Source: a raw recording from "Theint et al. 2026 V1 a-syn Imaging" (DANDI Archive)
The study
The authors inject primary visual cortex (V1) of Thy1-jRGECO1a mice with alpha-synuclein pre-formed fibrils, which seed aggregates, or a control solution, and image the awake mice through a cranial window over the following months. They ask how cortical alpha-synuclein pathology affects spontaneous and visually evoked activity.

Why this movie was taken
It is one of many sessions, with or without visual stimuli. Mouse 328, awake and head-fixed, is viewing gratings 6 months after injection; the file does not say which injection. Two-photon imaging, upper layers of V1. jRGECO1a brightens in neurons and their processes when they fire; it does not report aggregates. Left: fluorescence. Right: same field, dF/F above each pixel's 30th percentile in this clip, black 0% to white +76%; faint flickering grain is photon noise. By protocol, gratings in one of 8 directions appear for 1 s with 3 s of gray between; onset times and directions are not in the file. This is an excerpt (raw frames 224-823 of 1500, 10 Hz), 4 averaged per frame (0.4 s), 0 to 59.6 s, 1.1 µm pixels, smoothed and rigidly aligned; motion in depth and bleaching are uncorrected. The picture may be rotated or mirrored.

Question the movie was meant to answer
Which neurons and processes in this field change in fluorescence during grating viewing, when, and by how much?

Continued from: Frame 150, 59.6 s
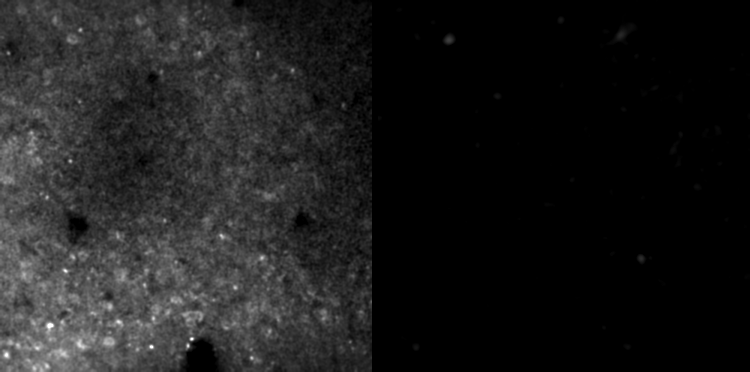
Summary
Spiking in layer 2/3-like V1 neurons admits calcium, which jRGECO1a reports. Somatic transients therefore mark individual cells' recent firing, while neuropil pools many dendrites and axons. Throughout the minute, activity was sparse and changed hands. A cell-rich cluster led at 0 s; neuropil was then raised from 0.4 to 2.4 s, from 4.0 to 6.4 s and again at 8.8-9.2 s. One sparser-region neuron rose about every 4 s, near 2, 6, 10, 14, 18, 22, 26, 30 and 34 s, faltered near 38 s, and returned at 42, 46, 50 and 54 s. Small groups also recurred, including an edge pair at 4.0, 12.8 and 18.0 s. Some neurons fired while their neuropil was quiet, including two at 36.4 s. The broadest recruitment came at 26.4 s, mainly in the cell-rich zone, with another at 57.2 s. Between episodes the field often went dark (20.8, 28.8, 43.2, 48.0, 55.2, 59.6 s). Small steady puncta hardly changed in these lulls, so they mostly reflect quiet neuropil. Abrupt falls fit the sensor's short half-decay of 0.11-0.18 s in V1 of such mice (PMC6181368).

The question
The movie answers much of this. It shows which soma-sized sites changed and when: a ring-shaped cell at 6.8 s, two sparser-region neurons and a corner pair at 25.6 s, a group beside the large vessel at 50.4 s. The strongest exceeded the +76% display limit, while neuropil usually changed by 5 to 15%; peak amplitudes of the brightest cells are clipped. Many neurons follow the 4 s grating cycle. Of 130 active sites, 41 were locked to it at p < 0.01, when about one is expected by chance, mostly firing 1.6 to 2.4 s into each 4 s of the clip. Black-screen recordings, including two of this mouse, had at most one such site each; two other grating recordings had 23 and 3. Grating drive is therefore well supported for a subset, while others fired irregularly. Exact onsets, direction tuning and any effect of alpha-synuclein cannot be judged. Processes are rarely identifiable.

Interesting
First, the 4 s neurons differ in selectivity. One answered on nearly every cycle, so it is probably broadly tuned; others answered only some, such as a mid-field cell strong at 22.0, 46.0 and 54.0 s, as direction-tuned cells would. Confidence in the timing is high, in tuning low; align traces to the stimulus log.

Second, neuropil rises and falls by up to a fifth while steady puncta do not. I am fairly confident this is shared activity rather than focus, though slight movement is possible near 2.4, 26.4 and 50 s. Gratings explain only part of it; arousal or running may add. Record running and pupil size, and add a calcium-insensitive fluorophore.

Third, many small puncta stay bright when nearby neurons dim. They may be sensor in lysosomes, as known for jRGECO1a (PMC4846379), and could reflect protein-clearance load; aggregates are not reported here. Persistence is clear, identity uncertain. Stain for LAMP1 and phosphorylated alpha-synuclein, and compare fibril-injected with control mice.

